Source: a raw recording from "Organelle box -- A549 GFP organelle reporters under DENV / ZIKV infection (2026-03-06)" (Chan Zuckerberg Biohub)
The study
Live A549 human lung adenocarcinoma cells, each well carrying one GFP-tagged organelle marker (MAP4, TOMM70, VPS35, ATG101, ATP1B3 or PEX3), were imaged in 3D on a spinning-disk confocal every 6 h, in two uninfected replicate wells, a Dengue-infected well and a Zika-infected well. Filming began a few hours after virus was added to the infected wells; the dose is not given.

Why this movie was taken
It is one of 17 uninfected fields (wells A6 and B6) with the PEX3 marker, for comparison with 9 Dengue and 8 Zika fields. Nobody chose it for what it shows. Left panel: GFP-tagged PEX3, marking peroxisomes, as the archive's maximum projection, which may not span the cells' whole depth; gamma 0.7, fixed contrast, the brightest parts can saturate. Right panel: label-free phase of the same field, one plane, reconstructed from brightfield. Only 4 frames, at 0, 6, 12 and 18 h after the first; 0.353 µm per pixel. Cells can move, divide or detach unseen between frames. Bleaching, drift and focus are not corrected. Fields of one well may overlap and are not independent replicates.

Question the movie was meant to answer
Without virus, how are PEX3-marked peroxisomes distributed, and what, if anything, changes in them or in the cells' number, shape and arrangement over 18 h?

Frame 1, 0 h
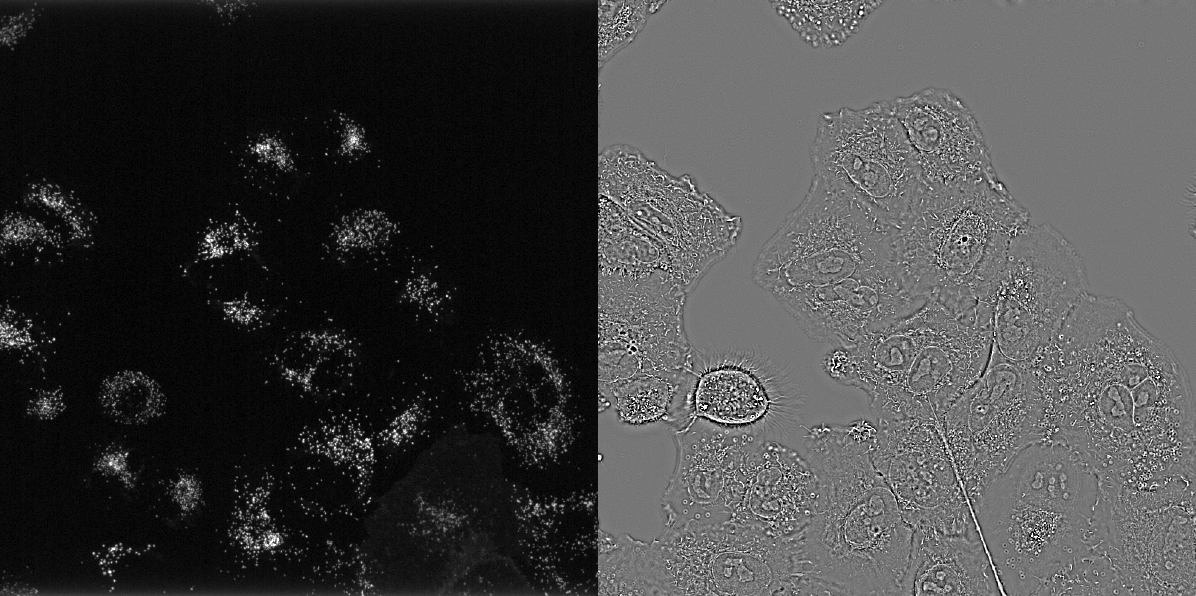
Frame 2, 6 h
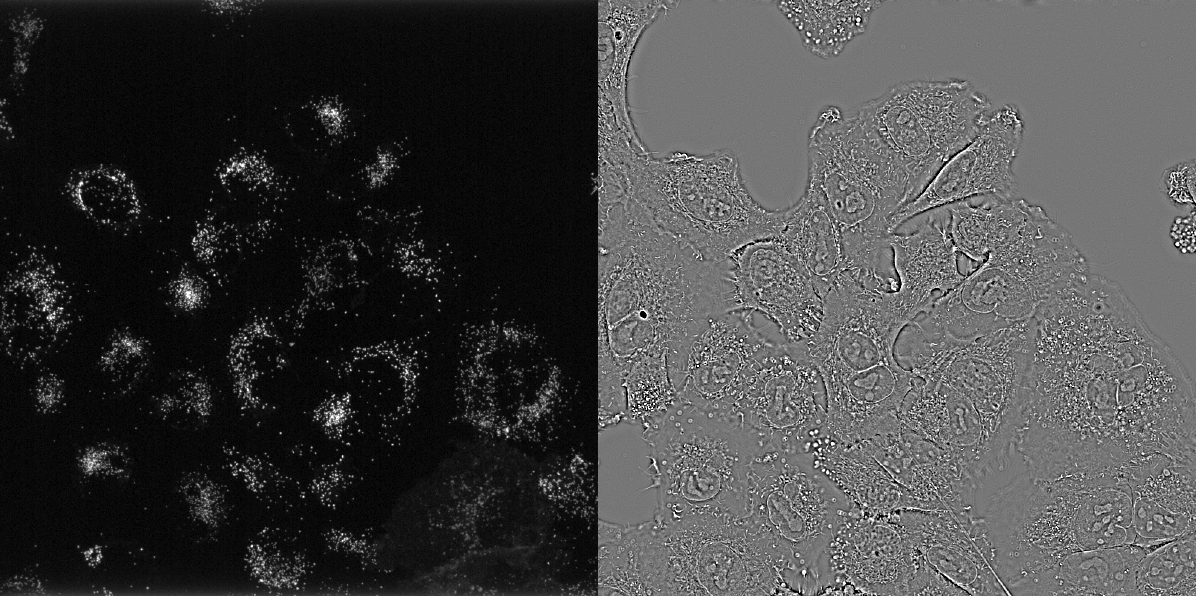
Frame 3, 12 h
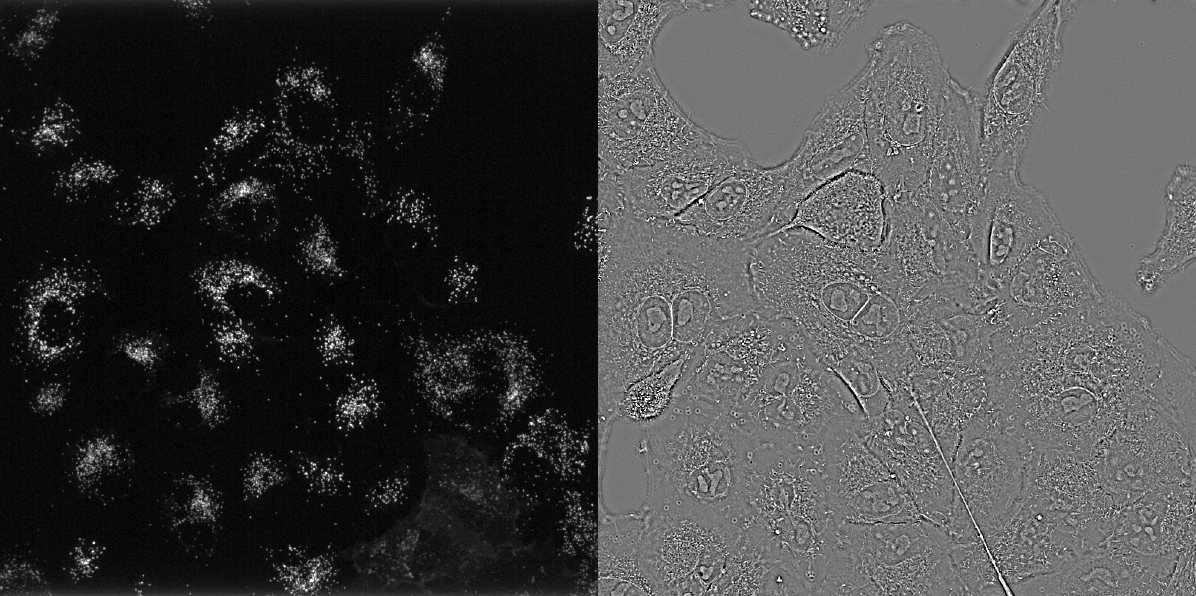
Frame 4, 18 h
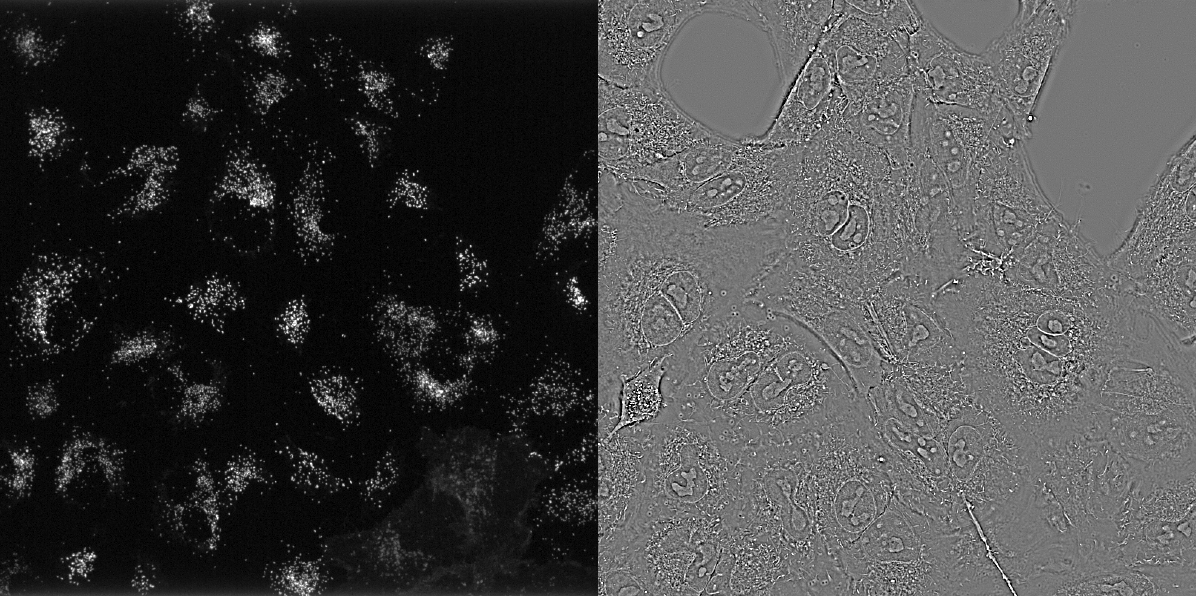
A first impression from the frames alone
Neighbouring cells with outline-filling diffuse PEX3-GFP signal and dim peroxisomal puncta, kept for 18 h. Seen: in every frame one patch is filled to its cell borders by faint diffuse signal, its puncta are dimmer than those of most neighbours, and from 12 h it holds two puncta groups. No other cells in the field show this. Known: PEX3 is normally a peroxisomal membrane protein, and when peroxisome assembly fails or PEX3 is in excess, it can be found in other membranes or be degraded. Inference: this may be a small sister group with a stable, inherited difference, such as mistargeted or cleaved tagged protein, an altered tag integration, partly failed peroxisome import, or high autofluorescence. Dim puncta together with a diffuse pool suggest GFP shared out differently rather than simple background, but background is not excluded.

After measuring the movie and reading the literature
A few cells glow over their whole area
In a dish of human lung cells whose glowing tag should mark only small organelles called peroxisomes, one small touching group also glows faintly right out to its cell edges for 18 hours; the cause is untested, but a few cells carrying the tag differently, or coming from another tagged line, is the likeliest.

PEX3 sits in the membrane of peroxisomes, so PEX3-GFP should appear as dots in otherwise dark cells. That is what 219 of 226 measured puncta clusters show in the first frames of six movies; the other 7 all lie in or against two patches, one here and one in a Zika field. Clusters only approximate cells, and the last frames (295 of 299) repeat the same fields.

In this uninfected field, the lower-right patch is filled to its border at about three times the background at all four times (medians 5.8-7.2 vs 1.8-2.1), and its dots are about half as bright as those elsewhere (32-42 vs 73-78). The observation is confirmed. At least two touching cells glow already at 0 h; that they are sisters is not shown.

What cannot be tested comes first: there is no untagged control, empty channel, co-stain, genotype, raw stack or movie of another marker. The cause is therefore open. A maximum projection flattens thickness and may brighten overlaps, so it could shape the pattern, but it could not create a sharp, cell-shaped patch that follows cells for 18 h.

The pattern leans towards the cell surface. Signal is equal over nucleus and thin lamella and about twice as strong along a line where glowing cells meet. The Zika patch also has nuclei equal to lamella (7.5-7.6 vs 7.6-7.9). Against this, free edges have no bright rim, and signal rises inward in some frames, as a soluble pool would. The patches also differ: dots in the Zika patch are broader and not dim at 0 h, dim by 18 h, so one cause for both is not established.

The likeliest cause, by inference, is a minority of cells from another tagged line or with a misplaced tag (about 55% together). Autofluorescence of large flat cells is the main rival (about 20%); equally wide puncta clusters at background count against it, without excluding it. Excess PEX3 or failed import fits less well: published PEX3-GFP excess goes to mitochondria, or to ER when ER-targeted (PMC4172262).

The record has no paper and does not mention such cells. No report of PEX3 spread over human cell surfaces was found, though the search was limited to open titles and abstracts. Heterogeneous tagged cultures are a known nuisance (PMC11037917). The modest lesson is to exclude such cells before comparing diffuse PEX3 between infected and uninfected wells, since one patch lies in a Zika field, and to check the line with an untagged control.

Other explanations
1. Raised green autofluorescence of large, flat, possibly senescent cells with autofluorescent granules: about 20%. For: both patches are large and flat; smooth dim signal; coarse puncta in ZIKV_4. Against: other clusters with equally wide spread are at background (for example 11.4 um radius at 2.22 and 9.1 um at 2.09 in main frame 1), and bright junctions are not expected from it. The deciding test, an untagged or empty channel, could not be run.
2. PEX3-GFP spilling from peroxisomes (excess PEX3 or failed import): about 13%. For: main-patch puncta are about half as bright. Against: excess PEX3-GFP is reported on mitochondria, and highly expressed ER-targeted PEX3-GFP on ER (PMC4172262); no threads or reticulum seen, though resolution is limited; ZIKV_4 puncta are not dim at 0 h. No co-stain.
3. Free cytosolic GFP, or a cytosolic marker such as VPS35: about 10%. For: no bright rim at free edges, inward rise in some frames. Against: nucleus equals lamella, bright junctions. A maximum projection weakens both arguments.
4. Out-of-focus light or a camera, stitching or projection fault: about 2%. Against: sharp cell-shaped border that moves with cells over four times; recurrence in another well.
Infection cannot explain the main movie, as its well is labelled uninfected.

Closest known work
Nearest opened: PMC4172262 (passages read). Same: PEX3-GFP in human cells, mostly peroxisomal, with extra membrane localisation in the few cells expressing it highly. Differs: transient overexpression in HeLa; extra signal on mitochondria (ER for an ER-targeted version), not filling the outline. Left as new: only two unexplained outline-filling patches in A549.
PMC11037917 (passages read): lentiviral parental lines for tagging are heterogeneous; differs - iPSCs, split mNeonGreen, no PEX3.
PMC12346671 (search opening only): false-positive cells from random integration in knock-in pools; differs - other loci.
PMC5064655 (opened; only reference passages returned): per abstract PEX3 enters the ER; no surface signal in what was returned.
PMC11217276 (passages read): PEX3 affects plasma-membrane ITGB3; not PEX3 itself at the surface.
PMC7659723 (search opening only): yeast Pex3-Inp1 tethers peroxisomes to the plasma membrane; not a diffuse pool.

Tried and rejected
Edge-brightening and out-of-focus light: rejected (moving sharp cell-shaped border, recurrence in another well). Normal spread of diffuse signal: rejected. One frame-1 'outside' box (4.22) was too close to the patch edge and was dropped. ATP1B3 carry-over as the specific answer: not claimed; signal seems too dim and no ATP1B3 movie was available. Rim at free edges as a membrane sign: looked for, not found. Common puncta phenotype in both patches: not supported. Sister-cell inheritance: not testable at 6 h spacing.

